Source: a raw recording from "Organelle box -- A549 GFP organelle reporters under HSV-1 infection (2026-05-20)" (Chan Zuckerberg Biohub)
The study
Live A549 human lung adenocarcinoma cells, each well carrying one GFP-tagged organelle marker, are left uninfected or given mCherry-tagged herpes simplex virus 1 (HSV-1) at MOI 3 and imaged by spinning-disk confocal.

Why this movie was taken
It is one of 16 infected fields (well B4) for the VPS35 marker; 9 uninfected fields (well A4) are the control. The collection allows organelles to be compared with and without virus; this field was not chosen for what it shows. Four panels of one field: top left, GFP-VPS35 (retromer / endosomes), maximum projection that may not span the whole cell depth; top right, label-free phase, one plane; bottom left, viral mCherry, which fills infected cells, one plane; bottom right, Hoechst (DNA), one plane. Eight frames, at 0, 3, 6, 9, 12, 15, 18 and 21 h after virus was added; 0.349 µm per pixel. Fluorescence is shown with gamma 0.7 and fixed contrast, and the brightest parts can saturate. There is no correction for bleaching, drift or focus. Cells can move, divide or detach unseen between frames. Fields of one well may overlap and are not independent replicates.

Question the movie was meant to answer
Over 21 h after virus is added, do the VPS35 signal, cell shape, nuclei and viral mCherry change, and if so when and in which cells?

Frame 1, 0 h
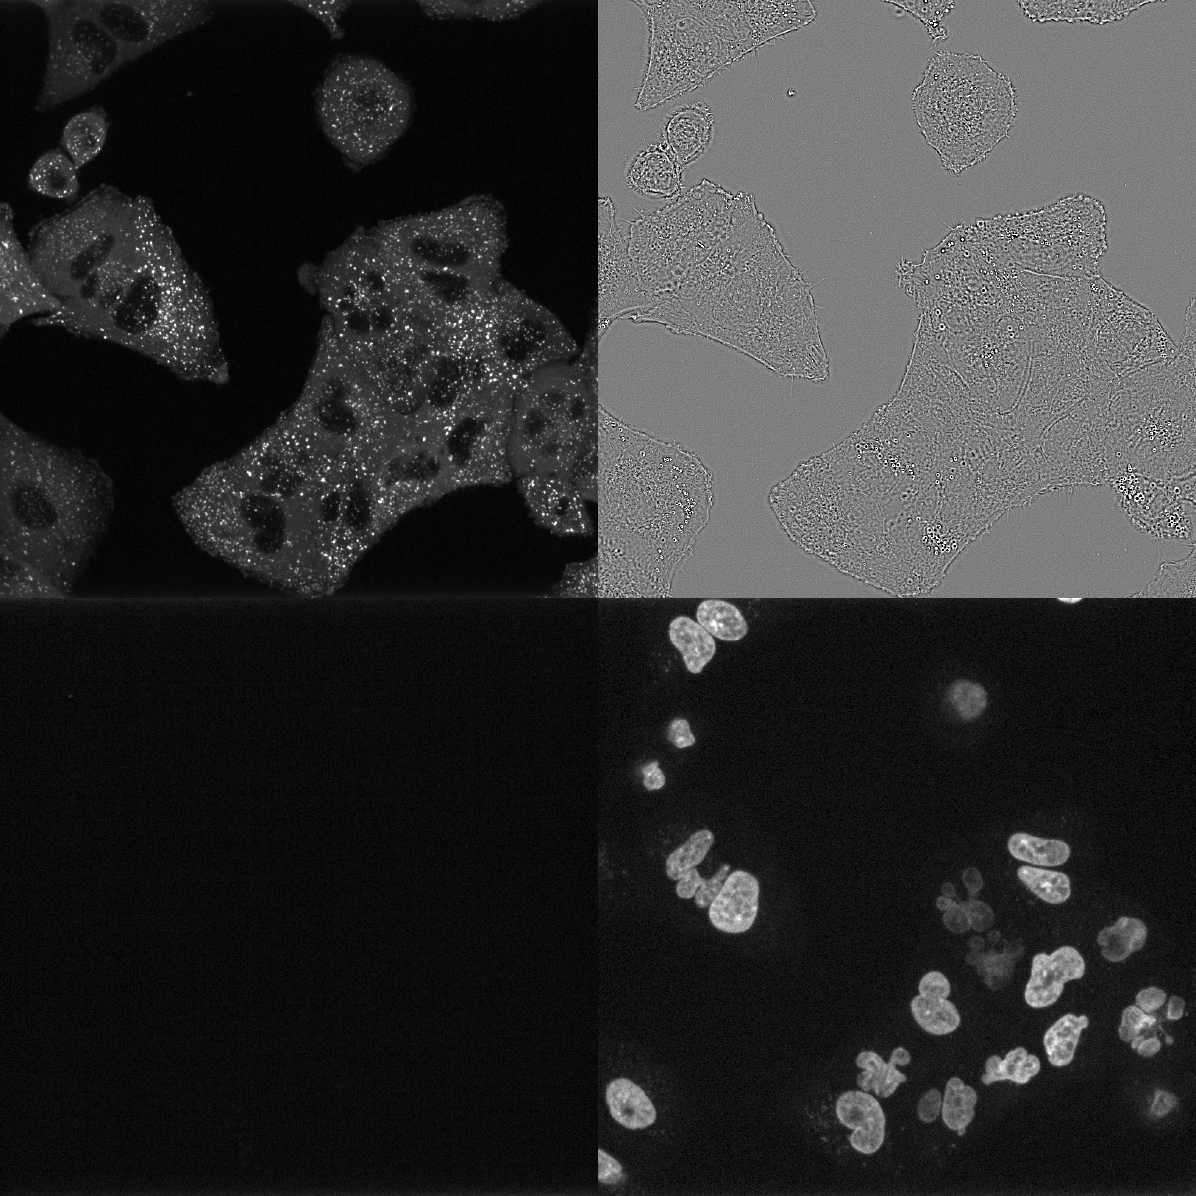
These A549 lung carcinoma cells are sorting endosomal cargo by retromer, the coat whose VPS35 subunit carries the GFP. VPS35 cycles between a cytosolic pool and endosome membranes, where retromer helps return receptors to the Golgi or plasma membrane instead of letting them go to lysosomes. Both pools are visible: discrete VPS35 puncta, presumably endosomes, lie scattered through the cytoplasm over a dimmer haze that is largely kept out of the nuclei. Puncta density and brightness already differ between cells, so later changes must be judged cell by cell.

HSV-1 must bring its capsid to a nuclear pore, deliver its DNA and express its genes before mCherry can accumulate. No cell contains mCherry above background, so infection is not yet detectable, though virus may already be bound or entering. The experiment asks whether viral takeover then alters endosomes, nuclei and adhesion.

Most cells are well spread, many joined in a flat island, while a pair of small rounded cells sits apart, either recently divided or poorly attached. Several nuclei are deeply lobed or accompanied by small DNA bodies, probably from faulty earlier divisions. Because this precedes any viral signal, lobed nuclei alone cannot be taken as a sign of infection here.

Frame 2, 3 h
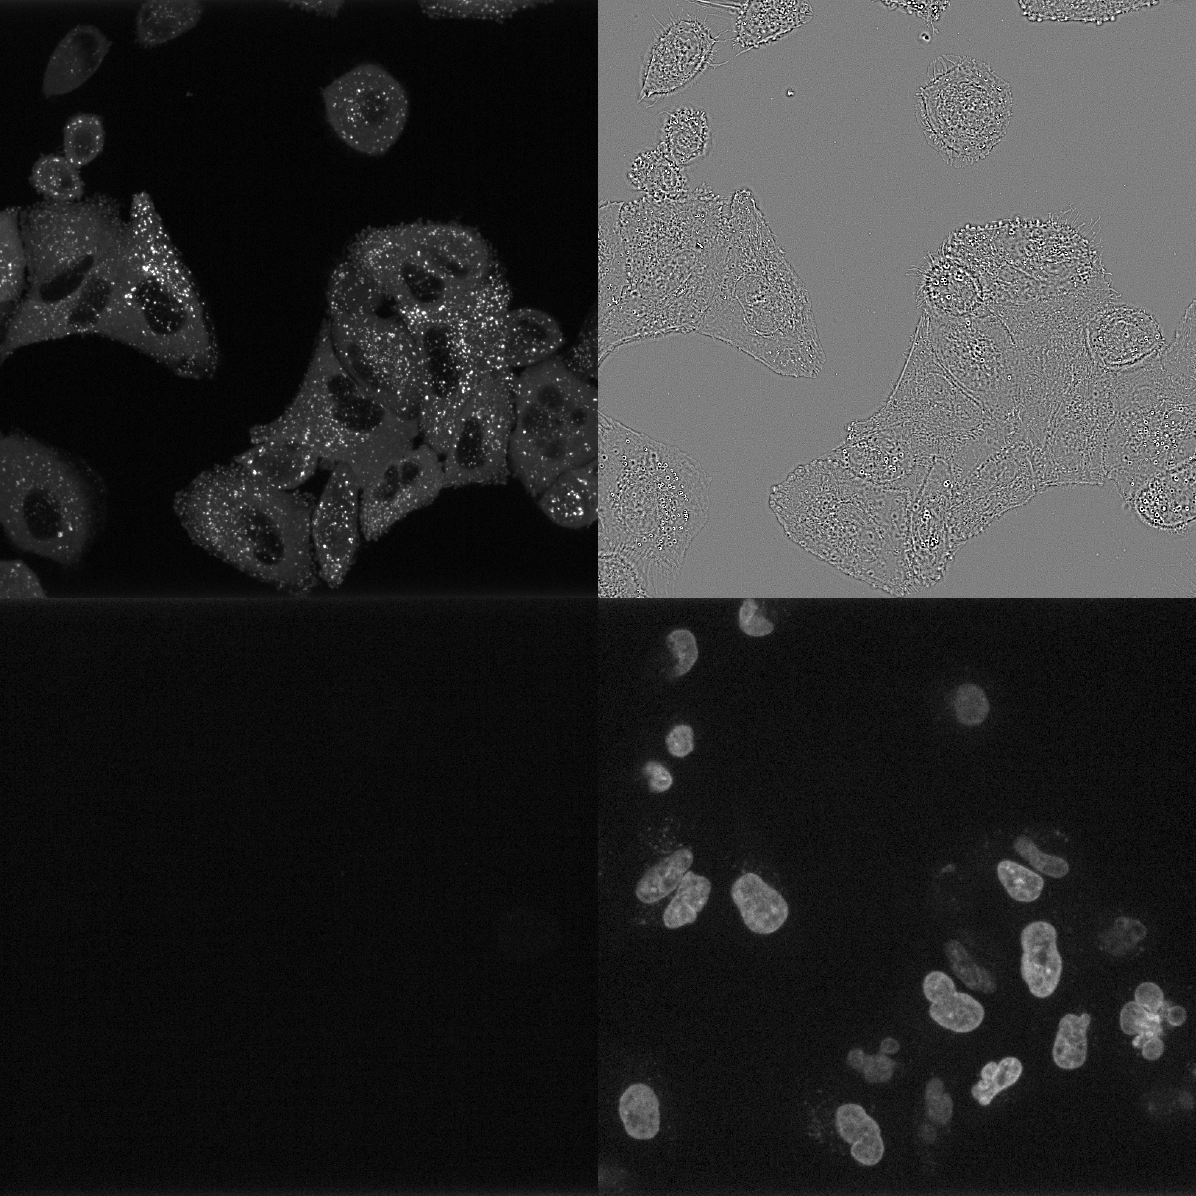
The cells are pulling in their edges and loosening from one another before virus-driven mCherry is clearly detectable. Gaps have opened in the island, several cells have rounded up, and others are fringed by fine retraction fibres, adhesive threads left as a margin withdraws. Contraction of the actin cytoskeleton and weakened adhesion probably drive this. The cells cover about 13% less of the field than at 0 h, whereas uninfected fields gain 3–15% over the same interval, so ordinary motility is an unlikely cause. Virus exposure is the better explanation, either entry or early viral gene expression, although a difference between the wells cannot be excluded. At most, a very faint mCherry haze coincides with one rounded cell beside the island, too weak to call infection.

VPS35 remains on puncta. They are now denser around nuclei in central island cells, which could reflect endosomes drawn inward or simply cell thickening, while the cells that have just separated and retracted in the upper-left corner are mostly diffuse.

One lobed nucleus in the left group has apparently become smoother, so some lobing may be reversible rather than fixed by faulty divisions, unless only the focus changed. Several dimmer nuclei may have left the focal plane as cells rounded.

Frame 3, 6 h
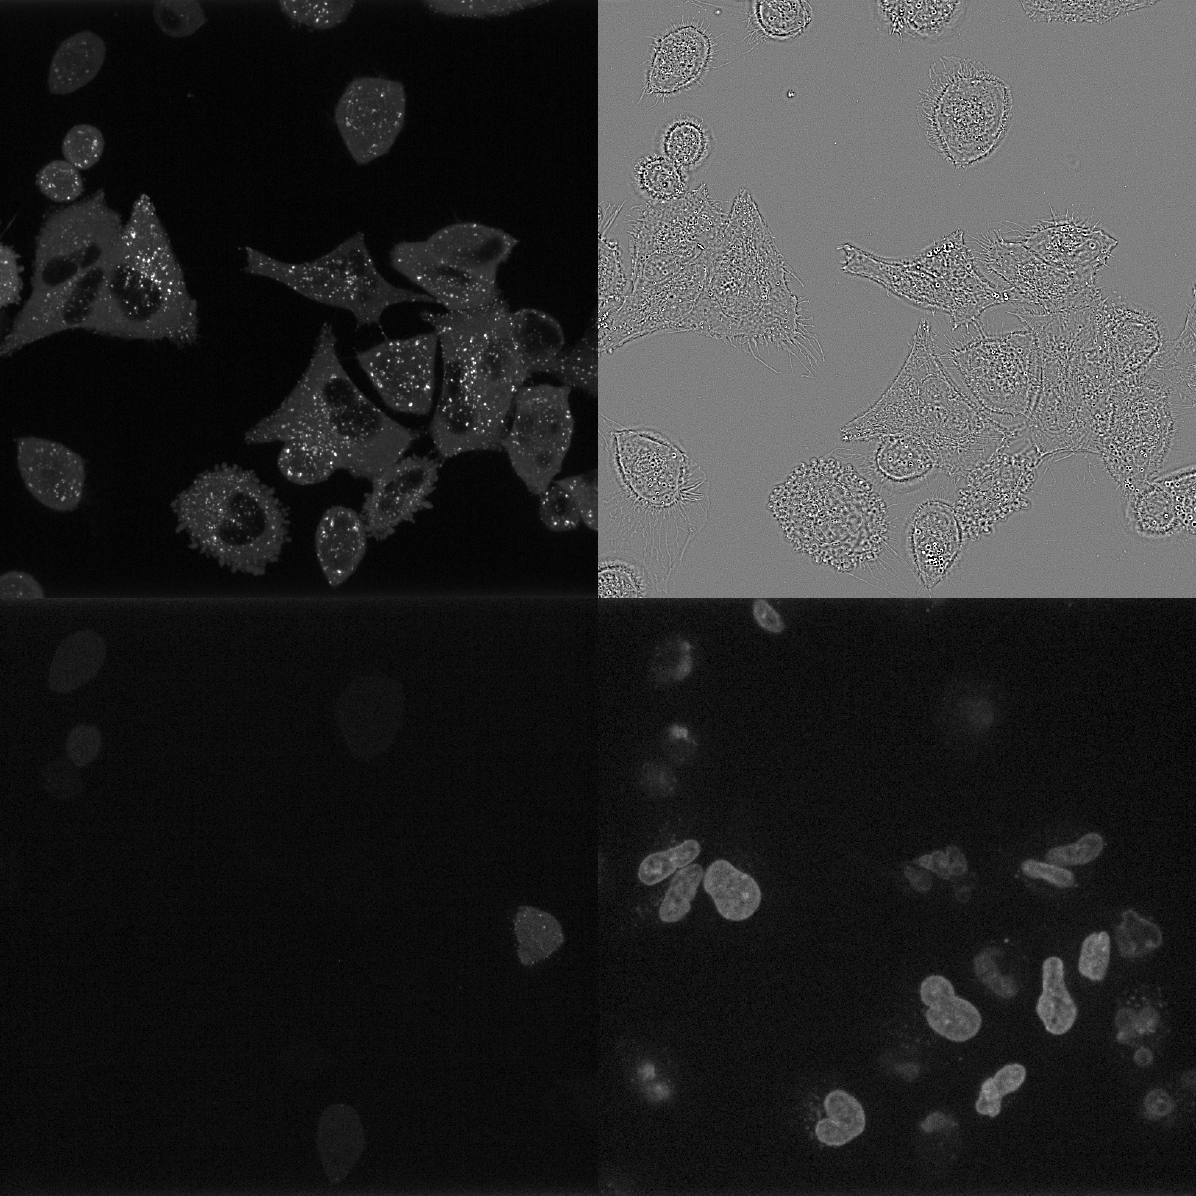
Viral gene expression is now established in a minority of cells. The rounded cell beside the island, which I held back from calling infected at 3 h, is now the strongest mCherry producer, so that haze was probably early expression. Weaker mCherry fills the isolated upper cell, the upper-left cell, the small rounded pair (one member barely) and a compact cell below the island. Unequal viral dose or entry time could explain the spread, although thin, flat cells may also hide weak signal.

In the brightest cell, Hoechst now forms a rim around a dim interior, consistent with HSV-1 replication compartments pushing chromatin outward, and VPS35 puncta look sparser. Other mCherry-positive cells keep puncta, so retromer loss is not general, and several of their nuclei are too blurred to judge.

The island keeps splitting, and some cells contract to spiky or fibre-fringed outlines without detectable mCherry. Contraction therefore does not track reporter level; undetected early infection or a virus-independent cause remains possible.

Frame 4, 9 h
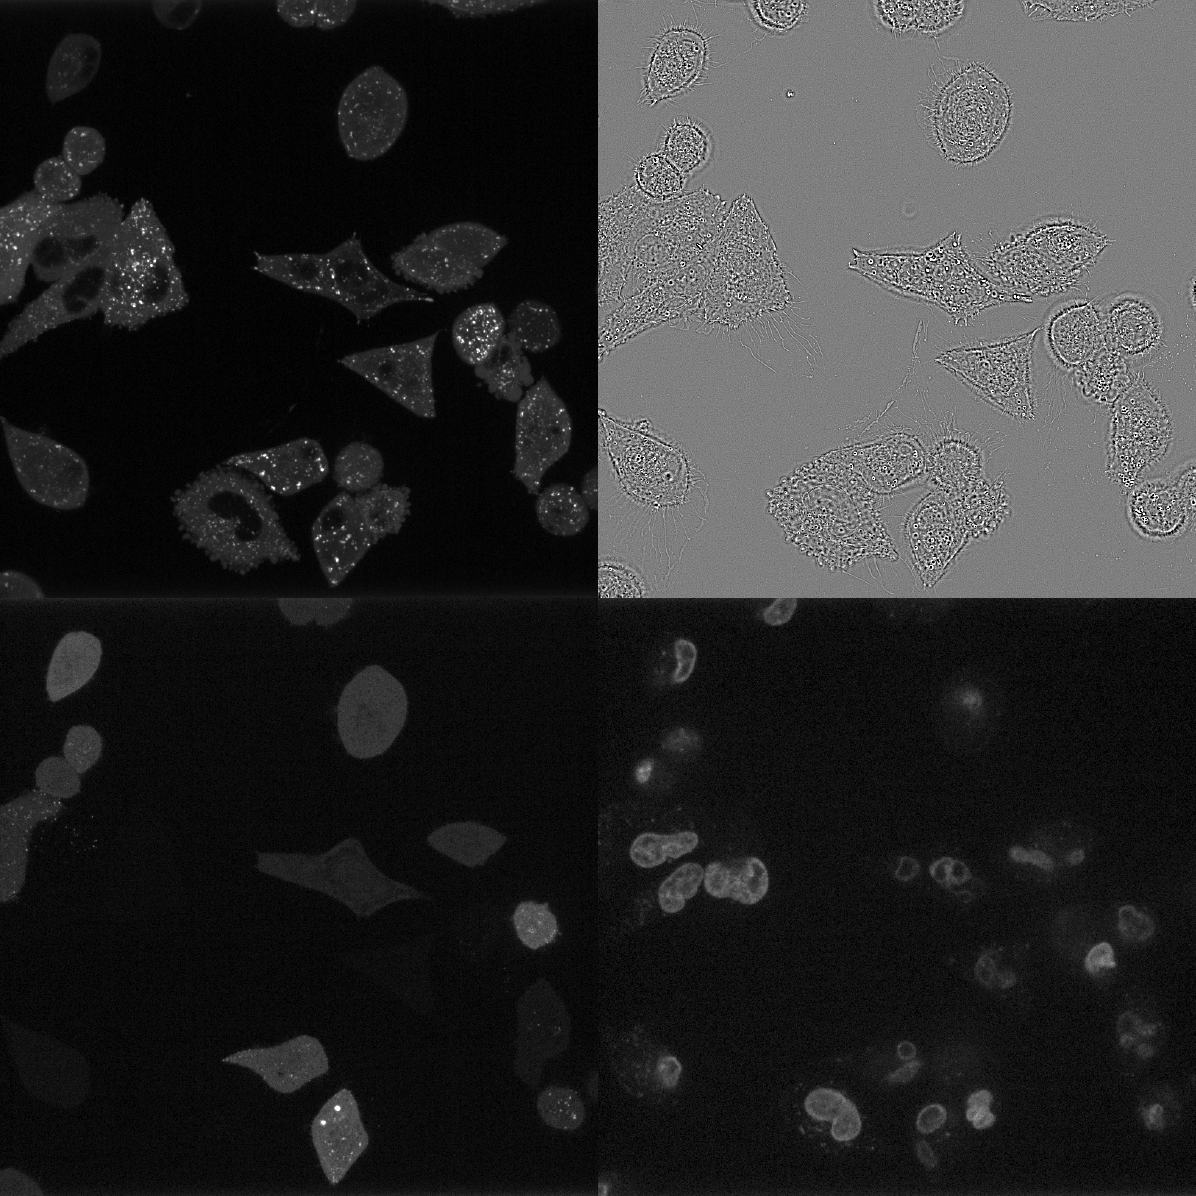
Viral gene expression has spread to most cells within three hours. mCherry has strengthened in the cells positive at 6 h and appeared in the stretched cell and others that were dark, including the edge cell of the left group, fitting staggered onset rather than two fixed classes. Several positive cells, including the stretched cell and the compact cells below, now show Hoechst rims around dim interiors, consistent with viral replication compartments displacing chromatin.

The island has collapsed: two large flat cells are gone and rounded cells sit near their sites, one packed with bright VPS35 puncta. They have probably contracted, leaving retraction fibres, which would concentrate endosomes rather than make more. The puncta-packed cell has at most a trace of mCherry and another rounded cell has none, so contraction still does not track the reporter.

Retromer remains on membranes, but VPS35 signal has dimmed in the upper and upper-left positive cells while puncta stay large and bright in the compact ones. In the rest of the left group, the middle cell shows mCherry specks without a diffuse signal, perhaps ingested material or lysosomes, and the right-hand cell is barely above background. The large spiky cell has no diffuse mCherry and stays spread. The right-hand cell's nucleus, an unbroken oval until now, is pinched into two lobes, and the middle cell's has become dumbbell-shaped, so nuclear outlines are changing here before the reporter is strong.

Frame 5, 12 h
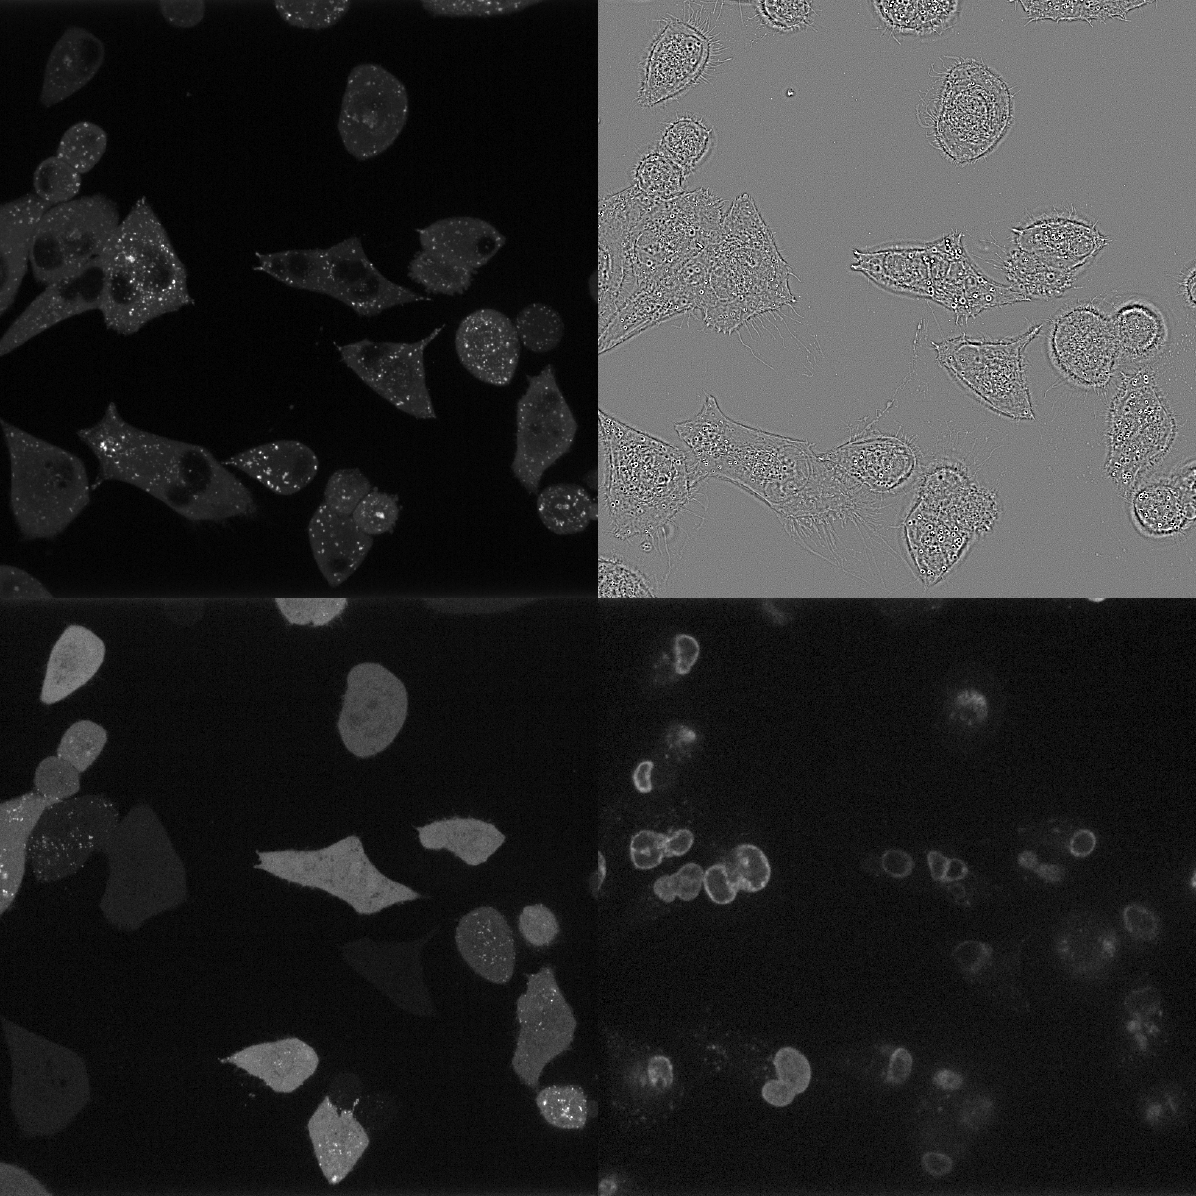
Viral gene expression is intensifying and moving into late-starting cells. The stretched cell and its lens-shaped neighbour brighten strongly in mCherry, and the puncta-packed rounded cell is now positive. In the left group the edge cell strengthens while the middle and right-hand cells gain a similar weak diffuse signal, so both now express viral genes. In the middle cell the specks were present before this haze and persist within it. Two small rounded cells against the compact cell also become faintly positive.

Hoechst rims sharpen in the lens-shaped cell and in the middle and right-hand cells of the left group, as viral replication compartments would produce. The large spiky cell, still mCherry-negative, keeps a filled nucleus and has re-spread into a long shape, so its contraction was reversible. The isolated lower-left cell also re-spreads, its footprint growing from about 580 to 770 µm² as its weak mCherry rises, so early infection does not prevent re-spreading.

VPS35 puncta become sparser in the stretched and left-edge cells, suggesting endosome remodelling or coat release, but stay large in the strongly positive compact cell. Reporter level alone does not predict retromer's state.

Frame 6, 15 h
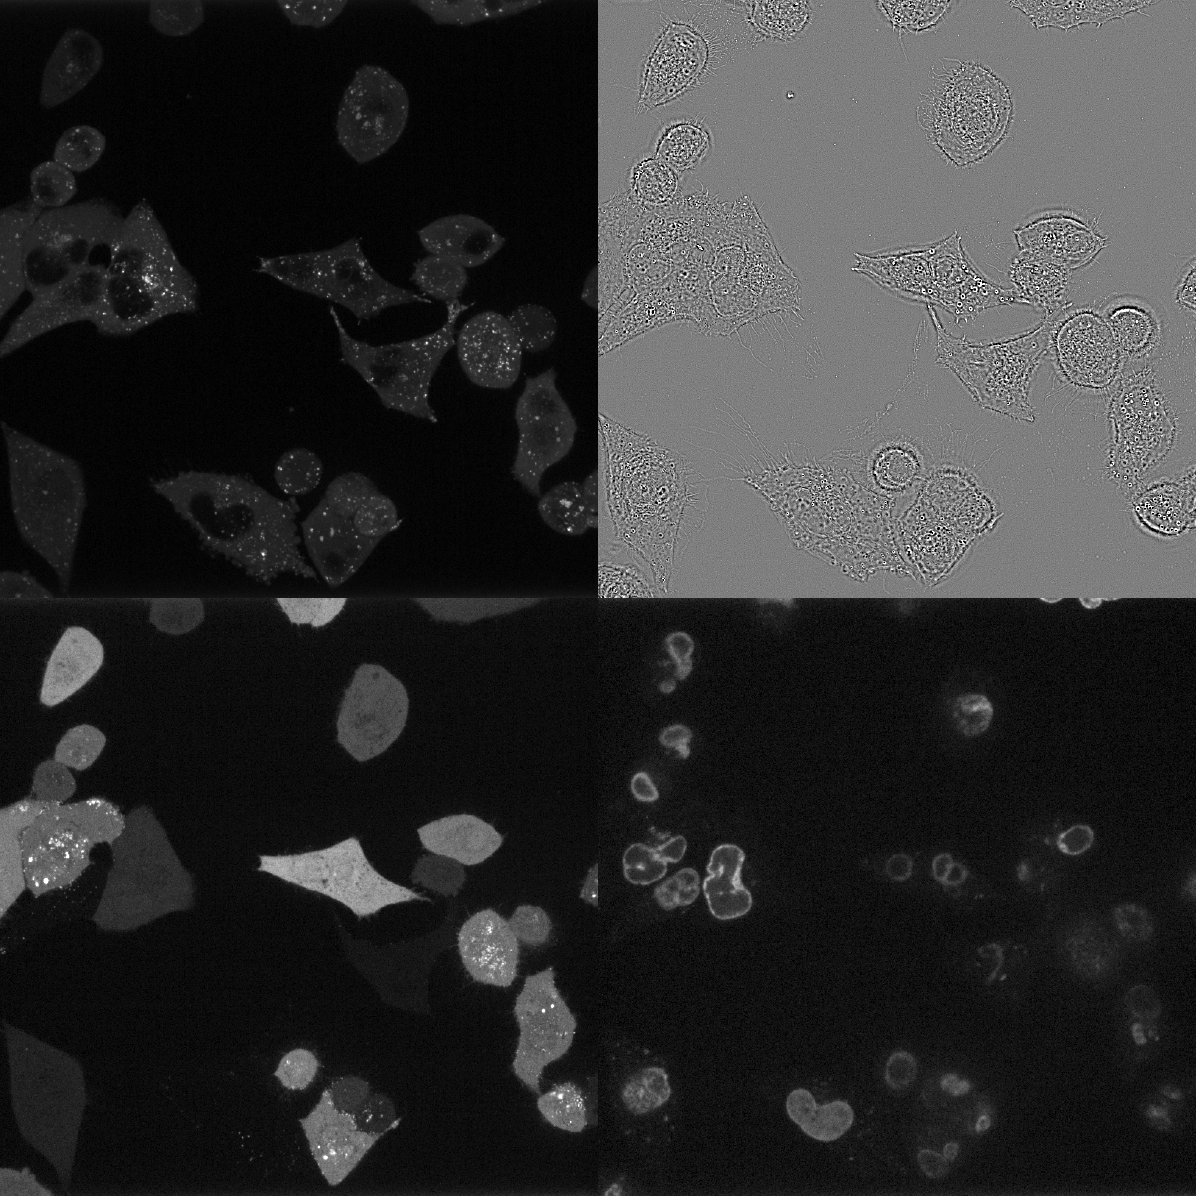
Late-starting cells are now in active viral gene expression. The middle cell of the left group brightens about fivefold on the display scale in diffuse mCherry. Its specks have grown, as they have in the strengthening puncta-packed round cell; mCherry collecting in lysosomes or autophagosomes is my guess. The small cell beneath the lens-shaped one turns positive, and the lower member of the left group shows specks with a barely detectable haze. The triangular cell stays very faint, yet it puts out long arms toward its neighbours, so weak viral expression has not stopped it spreading.

In the weakly positive right-hand cell of the left group, the nuclear lobes now form one peanut-shaped outline with a sharp rim and dim interior, consistent with expanding replication compartments despite low reporter.

The strongly positive teardrop cell has withdrawn its tail and rounded up, and its VPS35 puncta are smaller. Puncta also fade in the left-edge cell but persist in the round cell, while in the middle cell and the upper rounded cell VPS35 gathers in a bright patch beside or over the nucleus, so retromer's response remains uneven. The spiky cell, still without convincing mCherry and with a filled nucleus, has pulled in its long end, leaving retraction fibres: contraction and spreading continue there without detectable reporter.

